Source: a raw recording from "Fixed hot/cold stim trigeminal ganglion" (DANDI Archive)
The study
Two-photon calcium imaging of larval zebrafish while flowing water is warmed and cooled in a fixed sequence, to ask how neurons of the trigeminal ganglion (somatosensory neurons of the head) respond to hot and cold. The description also names the lateral hypothalamus.

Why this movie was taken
It is one of several planes in this fish, each with its own run of the sequence; it was not chosen for what it shows. The larva is 5 days old, nac -/-; Elavl3-H2B:GCaMP6s. The nuclear indicator brightens as calcium rises in neurons. The file name says 'vglut', possibly a second label. The plane is aimed at the trigeminal ganglion but may include neighbouring brain and ganglia; no structure is labelled. Single grey panel, 0-1073 s, 198 frames, each averaging 5.4 s, so brief events are blurred; 0.434 µm per pixel. Motion and bleaching are uncorrected; sideways or depth shifts can mimic activity. Water temperature: 25 °C at 0 s, 19.4 at 79 s, about 25 at 106-137 s, 30.8 at 175 s, 33.8 at 228 s, about 32 until 321 s, 19.4 at 416 s, 18.5 at 497 s, 25 at 545 s, 25.7 at 628 s, 32 at 664-736 s, 25.8 at 810 s, 24.5 at 870 s, 18.6 at 972 s, 28.7 at 1026 s, 26 at 1053 s, 31.3 at 1073 s.

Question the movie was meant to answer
Does fluorescence in any cells change with water temperature, and if so, where and when?

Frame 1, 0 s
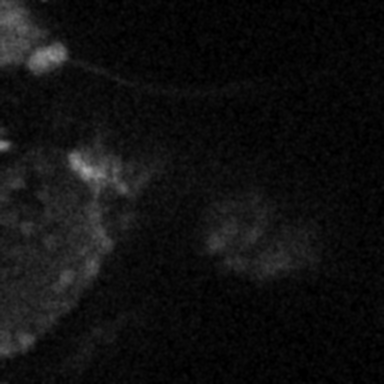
The system is the larva's head temperature sense. Trigeminal neurons sit in a ganglion beside the brain, each sending one axon to free endings in the skin and another into the hindbrain. In other work on larval zebrafish, nociceptive neurons respond to noxious heat even without the irritant receptor Trpa1b, and TRPV1 is a proposed heat receptor (PMC12633415); what senses cooling is less clear. Trigeminal neurons are reported to include cells excited by warming and others by cooling. Firing admits calcium, some of which reaches the nucleus, where H2B-GCaMP6s reports it slowly. The sequence will test whether cells follow temperature itself, its rate of change, or neither.

Neurons here form several groups: a large rounded tissue, probably brain, with brighter cells along its edge; a compact bright cluster next to a second tissue mass; a bright, branched group at the rounded tissue's border; and a dim, separate group farther out. The compact cluster could be ganglion, but shape alone cannot identify it. A thin process runs from it, probably a nerve fibre; because a histone-tagged indicator should stay in nuclei, a second label or stray indicator may reveal it.

The water is at 25 °C, so this is the starting baseline. The bright groups are not necessarily active: expression level, focal depth and any second label also set brightness, and only change over time can separate these.

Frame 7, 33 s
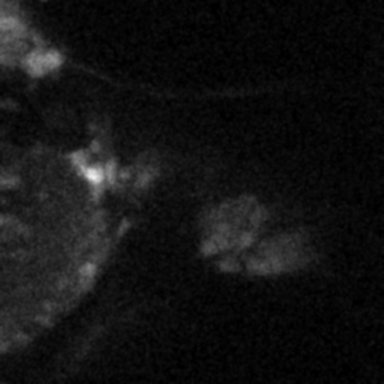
The head tissue has probably shifted in depth relative to the imaging plane, so this interval gives no clear sign of a temperature response. Over about 30 s, several groups change together: the outlying group, blurred at first, resolves into two lobes of packed cells split by a dark cleft. Some cells along the rounded tissue's edge fade while others appear, and the compact cluster changes outline. Calcium would change the brightness of nuclei but would not reveal a cleft or exchange one set of cells for another.

In the branched group, one spot brightens steadily from the first frames. Nuclear calcium could build up this slowly if cooling neurons were firing, but the spot rises in step with the lobes coming into focus and new cells come into view beside it, so depth shift explains it better. The water has only slipped from 25 to 24.3 °C by 30 s, so the real cooling has barely begun and is a poor explanation for so large a change. The test is whether this spot reverses on rewarming and brightens again at later coolings.

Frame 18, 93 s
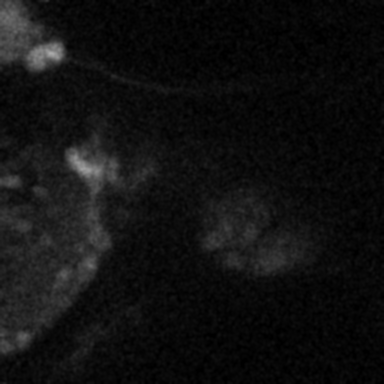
A cell, or a tight knot of cells, in the compact cluster is the first good candidate for a cooling response. The part nearest the thin process brightens between 54 and 65 s, stays bright through 82 s and is dimmer by 93 s, while its neighbour in the cluster changes little. The water reads 19.4 °C at 79 s, so cold-driven firing could have loaded this nucleus with calcium. The other groups hold their outlines during the rise, which favours activity, although the cluster also separates more clearly into two lobes, so a small depth shift could contribute.

The later fall is weaker evidence: by 93 s the outlying lobes have blurred and different cells line the rounded tissue, so the head has moved again.

The branched group's bright spot fades gradually, and is already weaker at 82 s, close to the cold reading. That argues against activity sustained by cold, but not against a transient response to falling temperature.

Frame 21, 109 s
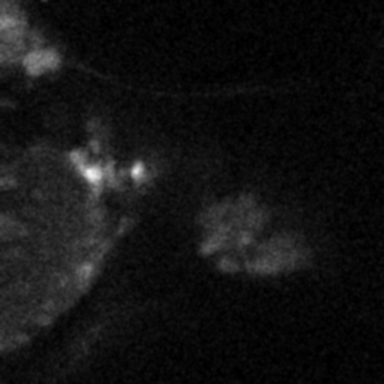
A cell just outside the branched group probably fires a burst as the water rewarms. Between 103 and 109 s a compact spot there goes, in a single step, from a faint smudge to one of the brightest objects in view, more than doubling. The water has risen from 19.4 °C at 79 s to about 25 °C by 106 s, so warming-driven firing could be loading this nucleus with calcium, though one burst cannot tie it to warmth.

The head is also moving with the water: it slid about 1.3 µm sideways during the cooling and is now sliding back, so depth probably changes with temperature too. The outlying lobes sharpen, cells along the rounded tissue's edge change and the compact cluster shifts. A spot inside the branched group brightens in step with the lobes, over several frames rather than one, which suits focus. A bright nucleus entering the plane could still explain the outside spot. If it is calcium, it should fade while its neighbours persist.

In the compact cluster, the part nearest the process keeps dimming until it no longer outshines its neighbour. That fits a cold response ending on rewarming, but the cluster's changing outline leaves depth shift possible.

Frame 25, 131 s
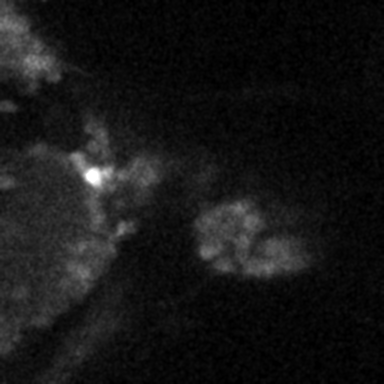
The spot outside the branched group fades as nuclear calcium should after a burst, which favours firing over movement. It loses about a third of its brightness by 114 s and most of its rise by 120 s, while the rounded patch around it and the outlying lobes become brighter and sharper. A nucleus leaving focus would more likely have dimmed with the tissue beside it. The water stays close to 25 °C throughout, so the burst was brief and does not report warmth as such.

The head is still drifting in depth: the lobes resolve into individual cells, the long process fades, a small group of cells emerges beside the rounded tissue's edge, and the patch fills out into what looks like a cluster of cells.

The spot inside the branched group stays bright and becomes slightly brighter while the water holds near 25 °C, and it is now partly clipped at the display's maximum. If that is calcium, it is not following the rate of temperature change alone; sustained firing, slow nuclear clearance or better focus could each explain it.

The compact cluster loses its smooth outline as other cells appear, so its dimming says little about the end of cold.

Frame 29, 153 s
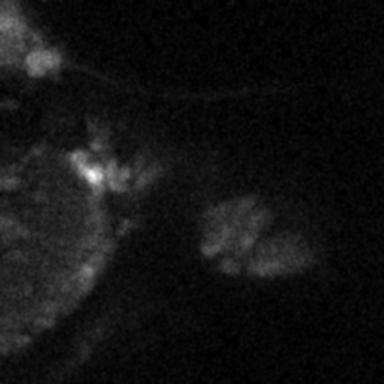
The head is probably drifting back toward a depth seen earlier, so no cell yet shows a convincing response to warming. The compact cluster regains its smooth, rounded outline and its thin process reappears by 147 s, while the outlying lobes and the small group beside the rounded tissue lose contrast. Activity cannot redraw a whole process and several groups at once. The water dipped slightly to 24.7 °C at 137 s, and the head may be following that dip with a short delay.

The branched group's bright spot holds through 142 s, then weakens as cells beside it change outline. Nuclear calcium could be clearing, but loss of focus explains the dimming equally well. Warming has started: the water is 25.5 °C at 143 s and passes about 28 °C by 153 s, yet this spot is not being driven upward by it so far.

In the compact cluster, the part nearest the process is no brighter than its neighbour. That fits the cold response I proposed at 93 s, provided this is the same plane, which I cannot confirm.

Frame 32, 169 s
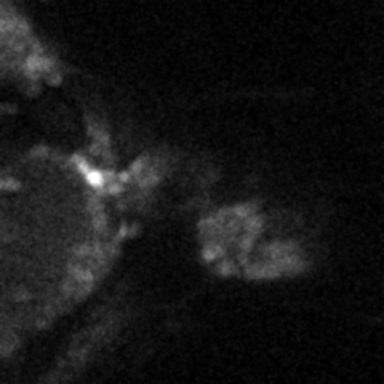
Warming may be starting to excite a small cell beside the branched group's bright spot, although the head has drifted again toward a depth resembling that near 131 s. The compact cluster loses its smooth outline by 169 s and its process fades, while the outlying lobes resolve into cells, the small group beside the rounded tissue returns and the rounded patch outside the branched group fills out. Between 153 and 169 s the water rises from about 28 to 30.6 °C.

The small cell is about two-thirds brighter than it was near 131 s, in a similar arrangement at 25 °C. Warming-driven firing could be loading this nucleus with calcium, but cells just beside it also sharpen, so the plane is not exactly the same.

The bright spot itself strengthens from 158 s, most clearly by 163 s. It was also bright near 131 s, at a similar apparent depth and about 25 °C, and it is partly clipped at the display's maximum, so it cannot show a graded response; focus remains the simpler explanation. A true warm response should hold even when the small group and lobes go out of focus again.

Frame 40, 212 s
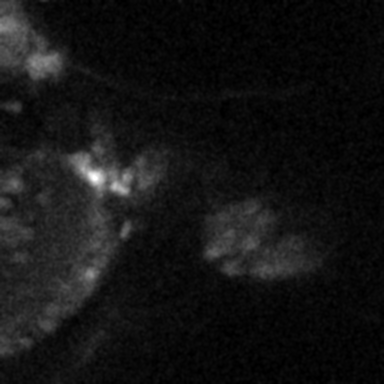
Warming has lifted a small cell beside the branched group's bright spot to a modest plateau, though not decisively. The water is 30.8 °C at 175 s, dips to 29.2 °C at 196 s and climbs past 32 °C by 212 s. From 169 to about 196 s the head holds fairly steady, the outlying lobes keep their cell pattern and the small cell stays well above its brightness at 25 °C, as sustained firing would make it. The bright spot itself sits partly at the display's maximum, so its plateau cannot say whether it tracks temperature.

The elongated cell beside the rounded tissue's edge brightens from 174 to 196 s in this steadier period, so warming-driven calcium is possible. It also sharpens into a compact shape, which suits a nucleus coming into focus, and it dims by 206 s, soon after the water's dip.

That dimming is hard to read because after 196 s the head drifts: the lobes blur, the compact cluster smooths, its process reappears and cells emerge inside the rounded tissue. The bright spot weakens too, while the small cell changes little. Movement that follows the dip in temperature could explain the elongated cell as well as calcium does.

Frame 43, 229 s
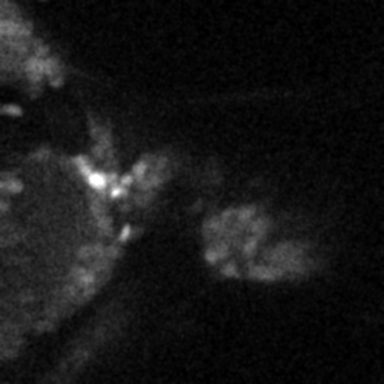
Heat probably excites the small cell beside the branched group's bright spot: as the water reaches its peak, 33.8 °C at 228 s, this nucleus brightens by about two-thirds between 218 and 229 s. Its immediate neighbours gain much less. The head also shifts over these frames, toward the depth seen near 169-191 s, but returning to that arrangement cannot explain the rise, because there, at about 30 °C, the same cell was little more than half as bright. Calcium entering with heat-driven firing fits better.

The shift itself shows in the compact cluster, which breaks into smaller cells as its process fades by 229 s, while the outlying lobes and the rounded patch beside the branched group resolve into cells. The bright spot and the elongated cell beside the rounded tissue both strengthen at the same time. The bright spot is clipped at the display's maximum, so it says nothing about graded warmth coding, and the elongated cell's earlier dimming at 212 s may partly have been loss of focus.

A cell at the near edge of the rounded patch flares at 218 s, before most of the shift, and is weaker by 223 s. It lies close to the spot that flared at 109 s, so a brief repeated burst is likely, but not one tied to this heat.

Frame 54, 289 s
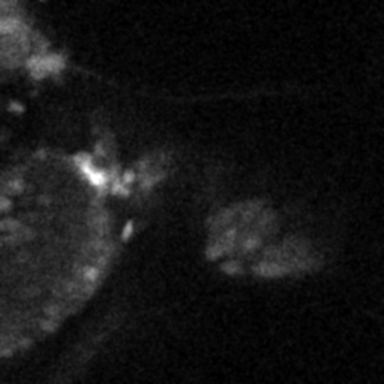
The small cell beside the branched group's bright spot peaks and then adapts, the clearest warming response so far. It is brightest at 234 s, just after the water's peak of 33.8 °C, about twice its level at 218 s, and then decays to near that level by about 272 s while the water cools only to about 32 °C. The outlying lobes keep their pattern and brightness from 229 to 251 s, so calcium entering at the hottest point and then clearing fits better than movement. A sharp peak followed by slow decline suggests a strong response to rising or extreme heat with weaker firing in steady warmth.

From about 256 s the head drifts slowly in depth: the rounded tissue's rim sharpens, cells emerge inside it, the rounded patch and the upright limb of the branched group fade, and the compact cluster regains a smoother outline and clearer process by 289 s.

The bright spot stays strong but clipped at the display's maximum, and from about 240 s the cells along the limb beside it join it into one bright streak; the changing shape points to different nuclei entering the plane.

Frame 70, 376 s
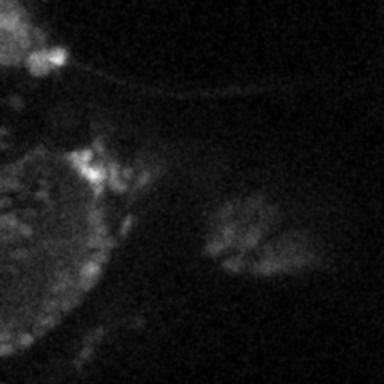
The cell, or tight knot of cells, at the process end of the compact cluster brightens again during the second cooling, which strengthens the cold-response candidate from 93 s. This end is no brighter than its neighbour through 332 s, gains slightly by 349-354 s, and is clearly brighter at 364-376 s, while the other half changes much less. The water falls from 31.8 °C at 321 s through about 28 °C at 354 s to about 25 °C at 376 s, so the rise begins during cooling and before the water is cold; firing driven by falling temperature could be loading this nucleus with calcium.

The small cell beside the branched group's bright spot falls over the same period by more than a third, as a warmth-excited cell should, and the elongated cell dims by about half from its peak near 326 s. Opposite changes in different cells suit temperature coding, but the head also slides back as the water cools: the outlying lobes blur and the compact cluster divides into two lobes. However, the process was also visible near 153, 212 and 289 s without the bright process end, so returning to that depth range alone does not explain it.

The bright spot persists well after 321 s and weakens only as its outline changes, giving no clear link to warmth.

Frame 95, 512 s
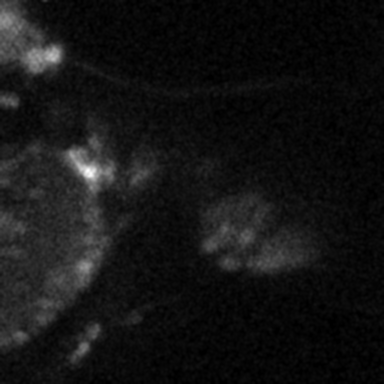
The process-end cell, or tight knot of cells, in the compact cluster now gives the strongest evidence for a cooling response. It is brightest at about 403-424 s, as the water reaches 19.4 °C, falls by about a fifth by 447 s, and then stays well above its warm-water level until about 506 s while the water holds between 19.4 and 18.5 °C. A large response to falling temperature followed by weaker, sustained firing in steady cold would explain this, though slow drift could contribute. By 512 s it is dimmer, but the water has begun rewarming. The process and outlying lobes stay recognisable throughout.

The small chain of cells outside the rounded tissue is a second cold candidate. It brightens from about 381 to 409 s, more than doubling, then varies irregularly from frame to frame but remains visible through the cold. The nearby elongated cell had already faded by about 398 s, so focus could account for part of both.

A spot just outside the branched group jumps in one step at about 447 s, then fades over about half a minute while its neighbours persist. It lies where the spot flared at 109 s, so this is probably the same cell bursting; because no warming is recorded, rewarming is not required and spontaneous firing is likelier.

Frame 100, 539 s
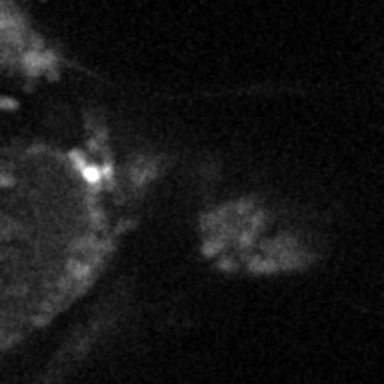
Both cold candidates switch off as the water rewarms, from 18.5 °C at 497 s through 21.3 °C at 523 s to 25 °C at 545 s. The process-end cell of the compact cluster loses nearly a third of its brightness between 512 and 523 s and no longer outshines its neighbour by 528 s. The chain outside the rounded tissue loses about half over the same steps, leaving a diffuse band. The outlying lobes keep almost the same brightness until 523 s, so this dimming precedes the main shift in depth and fits nuclear calcium clearing as cold-driven firing stops.

The head then drifts: by 539 s the lobes resolve into cells and new cells appear under the compact cluster, much as near 131, 169 and 229 s. Inside the branched group, the bright spot strengthens sharply between 523 and 539 s while its neighbours gain less. Warming-driven firing could be loading this nucleus with calcium, but its earlier recoveries came with this same arrangement. Because the tissue itself moves with temperature, timing alone cannot separate the two, and focus is the simpler reading.

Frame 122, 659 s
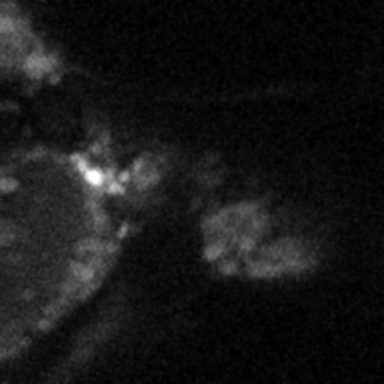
The small cell beside the branched group's bright spot responds again as warming begins. It is nearly flat from 566 to 626 s with the water close to 25 °C, then nearly doubles between 626 and 654 s as the water climbs from 25.7 °C to about 30 °C. Its rise starts by 642 s, while the outlying lobes are still losing brightness, so focus does not explain its beginning; warming-driven calcium does. The elongated cell near the rounded tissue also strengthens by 659 s, but there the rounded patch fills out and the long process fades, so the head has shifted again.

At the rounded patch's near edge, the cell that burst at 109 and 447 s jumps at 566 s, in steady 25 °C water, and again at 648 s. Bursts at such different temperatures point to spontaneous firing.

The bright spot stays near its maximum from 539 to 621 s while the water holds close to 25 °C, dips at about 637-648 s with the lobes, and recovers by 659 s. It is partly clipped at the display's maximum, so sustained activity and a strongly labelled nucleus in focus cannot be told apart. Another small cell just outside it emerges gradually from 577 s, before the warming, so heat did not start its rise.

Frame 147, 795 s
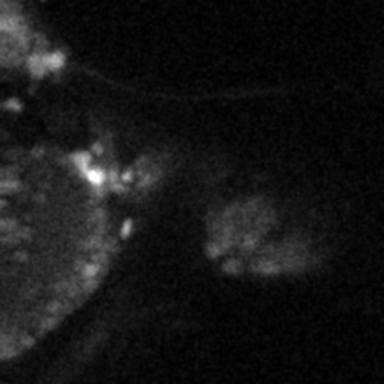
The two candidate temperature cells move in opposite directions as the water leaves its warm plateau, each as expected. The process-end cell, or tight knot of cells, in the compact cluster brightens during a third cooling: it stays level to about 767 s, gains a little by 773 s and is clearly brighter at 795 s, as the water falls from 32 °C at 736 s to about 28 °C. Because the water is still above baseline, falling temperature is a better candidate trigger than absolute cold. The small cell beside the branched group's bright spot holds high through the 32 °C plateau and drops by about a third between 773 and 795 s, as warmth-driven calcium would. However, the head slides as the water cools, the outlying lobes blur and the rounded patch dims, so movement still contributes.

The cell at the rounded patch's near edge bursts at about 686, 708 and, most strongly, 735 s, each fading within a few frames while the water is steady at 32 °C. No change of temperature drives these; spontaneous firing, perhaps easier in warmth, is likely.

The elongated cell keeps gaining to about 762 s and then falls by about a quarter or more during cooling, so it is not clearly independent of temperature. The isolated cell below the cluster flares at 773 s and is weaker by 795 s, one of several flares it has shown.

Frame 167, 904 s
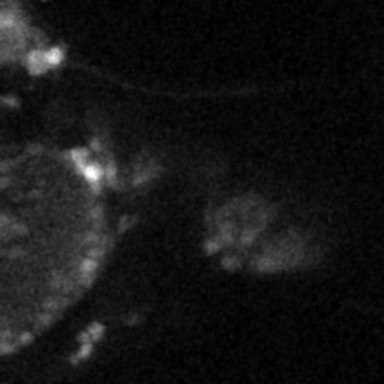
The process-end cell, or tight knot of cells, in the compact cluster probably responds to falling temperature, and this interval adds a fourth rise. It keeps brightening to about 833 s, dims by about a third to 871 s as the water settles from 25.8 °C at 810 s to 24.5 °C at 870 s, then brightens again from 882 to 904 s, early in the cooling to 19.1 °C at 924 s. At 898 s it is almost twice as bright as at 637 s, when the head had much the same arrangement but the water had been near 25 °C for over a minute; focus alone cannot explain that.

Movement is not excluded: the chain outside the rounded tissue emerges from about 871-888 s and the elongated cell fades, as in the second cooling. But the chain did not appear with the rise at 795 s, so the two changes can be separated, and the chain may need colder water.

The isolated cell below the cluster flares again at 866-888 s while the water is near 24.5 °C, which suggests spontaneous bursts. The small cell beside the branched group keeps dimming to about 844 s, brightens briefly at about 855-860 s in steady water, then fades, so not all of its activity is driven by warmth.

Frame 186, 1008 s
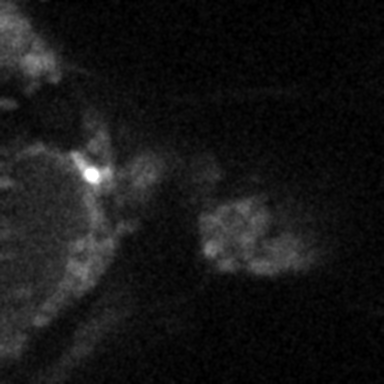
The process-end cell, or tight knot of cells, in the compact cluster completes a fourth cooling response, probably driven by falling temperature. It intensifies to a peak at about 925-942 s, as the water reaches 19 °C, stays bright to 964 s, and dims sharply by 975 s, beginning just before the water starts to rewarm from 18.6 °C at 972 s. It matches its neighbour by about 985 s. The outlying lobes barely change in brightness over these frames, and the cluster's outline and the thin process persist, so the dimming precedes the obvious depth shift. Calcium clearing as cooling slows would explain it, followed by rewarming.

The chain outside the rounded tissue strengthens again, most clearly between 904 and 931 s, stays distinct to 975 s and is lost by 991 s as the water warms. It has now brightened in both prolonged cold periods but not in the shallower third cooling, so its cells may be driven by cold itself; depth could still contribute.

The head then shifts during rewarming: by 1008 s, at about 28 °C, the cluster breaks up and the outlying lobes resolve into cells, as near 539 s. The branched group's bright spot surges at the same step. Warming-driven firing could contribute, but this repeated pairing with movement still favours focus.

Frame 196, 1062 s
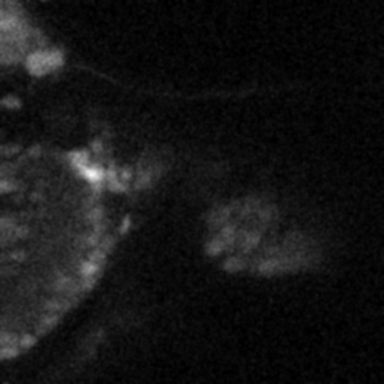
The elongated cell beside the rounded tissue is only a weak candidate for a warming response, because it strengthens here while the water cools. It emerges from a faint patch at 1024-1035 s, around the 28.7 °C reading at 1026 s, and is brightest at 1046-1051 s, by which time the water has fallen to about 27 °C. The outlying lobes and branched group largely keep their pattern. It did strengthen in both earlier warm periods and fade in later coolings, so slow nuclear calcium is possible, but it sharpens as it brightens, and temperature-linked drift in depth could do the same.

The small cell beside the branched group's bright spot rises only modestly near 28 °C. With the outlying lobes looking much as they did at 669-686 s, it is about half as bright as it was then, at 32 °C; that is what a cell tuned to warmer water should do.

The cell at the near edge of the rounded patch flares at 1046-1051 s and fades by 1062 s. Its flares have come at several temperatures, which suggests spontaneous firing.

By 1062 s the head has probably shifted: the bright spot weakens, the lobes dim, and the compact cluster turns smooth as its process reappears. The water dipped to 26 °C at 1053 s, but the process end does not outshine its neighbour, so this is not the selective response seen earlier.

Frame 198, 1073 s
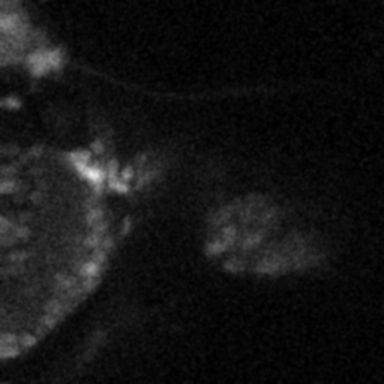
The small cells just outside the branched group brighten as the water warms from 26 °C at 1053 s to 31.3 °C at 1073 s, which adds modestly to the case that one of them responds to warmth. They gain by 1068 s and stay distinct at 1073 s, while the outlying lobes hardly change in brightness from 1062 s. But they also separate into sharper shapes as the rounded patch changes and the bright spot spreads into a streak, so the head is probably still drifting in depth.

The elongated cell beside the rounded tissue dims over the same warming, which weakens its case further. Nuclear calcium could still be clearing after the brief cooling, but the lobes also lose cell detail, so loss of focus fits as well.

The compact cluster's process-end cell or knot of cells stays no brighter than its neighbour, as expected if it does not respond to warming. Its four rises during cooling remain the best evidence for temperature sensitivity here; the small cell's peak at 33.8 °C is the best sign of a warming response. Neither cell's identity as trigeminal is proven.

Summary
Trigeminal neurons carry skin temperature signals to the hindbrain. Firing raises calcium, which nuclear GCaMP6s reports slowly. In this movie, the clearest temperature response comes from one cell, or tight knot of cells, in a compact cluster beside a tissue mass, at the end nearest a thin process. It brightened around all four coolings, peaking at about 76-82, 403-424, 833 and 925-942 s. In the long second cooling it fell by about a fifth from its peak but stayed bright until rewarming began, so it probably combines a strong response to falling temperature with weaker firing in steady cold. A small cell beside the branched group's bright spot does the opposite: it peaked at 234 s, just after the hottest water, rose again in the second warm period and faded with cooling.

The head moved with the water: it slid sideways by about 3 µm in all, following temperature closely, and depth shifted too. Exchange of cells and outlines near 131, 169, 229, 539 and 1008 s is probably this movement. The branched group's bright spot is clipped at the display's maximum in these arrangements, so it neither supports nor excludes warmth coding. No group is proven trigeminal.

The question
Yes, probably, in a few cells. The process end of the compact cluster brightens with cooling. At 898 s (22 °C, cooling) it is nearly twice as bright as at 637 s (27 °C), and at 833 s (25 °C, after cooling) over half again as bright as at 1062 s, although the surrounding tissue matches closely in each pair. In a separate recording of a neighbouring plane from the same fish, what appears to be the same cell brightens in the deep coolings while its surroundings dim, about 50% above matched frames at 24 °C or more. Uncorrected movement could still add to these changes.

The small cell beside the bright spot probably responds to warmth. With the outlying lobes matched, it is dimmest near 28-29 °C (1024-1035 s), brighter near 30 °C (190-196 s) and at 32 °C (664-686 s), and brightest at about 33.5 °C (234 s). A chain of cells outside the rounded tissue brightens in the two prolonged cold periods, with more doubt. The elongated cell mostly follows warmth but brightened at 1046 s as the water cooled, so its case is weak.

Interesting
1. The process-end cell may encode both cooling and cold. It brightened as water fell from 32 to 25.8 °C, and faded as the water settled near 24.5 °C, yet stayed bright through about 90 s of steady cold near 19 °C. I am moderately confident. Ramps of different speeds and long holds, with a faster indicator and a calcium-insensitive nuclear reference, would separate rate from level, adaptation and movement.

2. A cell at the near edge of the rounded patch fires brief bursts, jumping in one frame and fading over the next few, at about 109, 218, 447, 566, 648, 686, 708, 735 and 1046-1051 s. They came in cold, neutral and warm water, so they are probably spontaneous, perhaps more frequent in warmth. I am fairly confident they are activity. Long recordings at constant temperatures would test whether warmth changes their rate.

3. A long process is visible at the compact cluster although the indicator is nuclear. A second label, perhaps the 'vglut' one, could be marking a sensory nerve, or the indicator may leak. I am confident it is there, but not what it is. Separate-channel imaging and tracing it to skin or hindbrain would help identify the cluster.

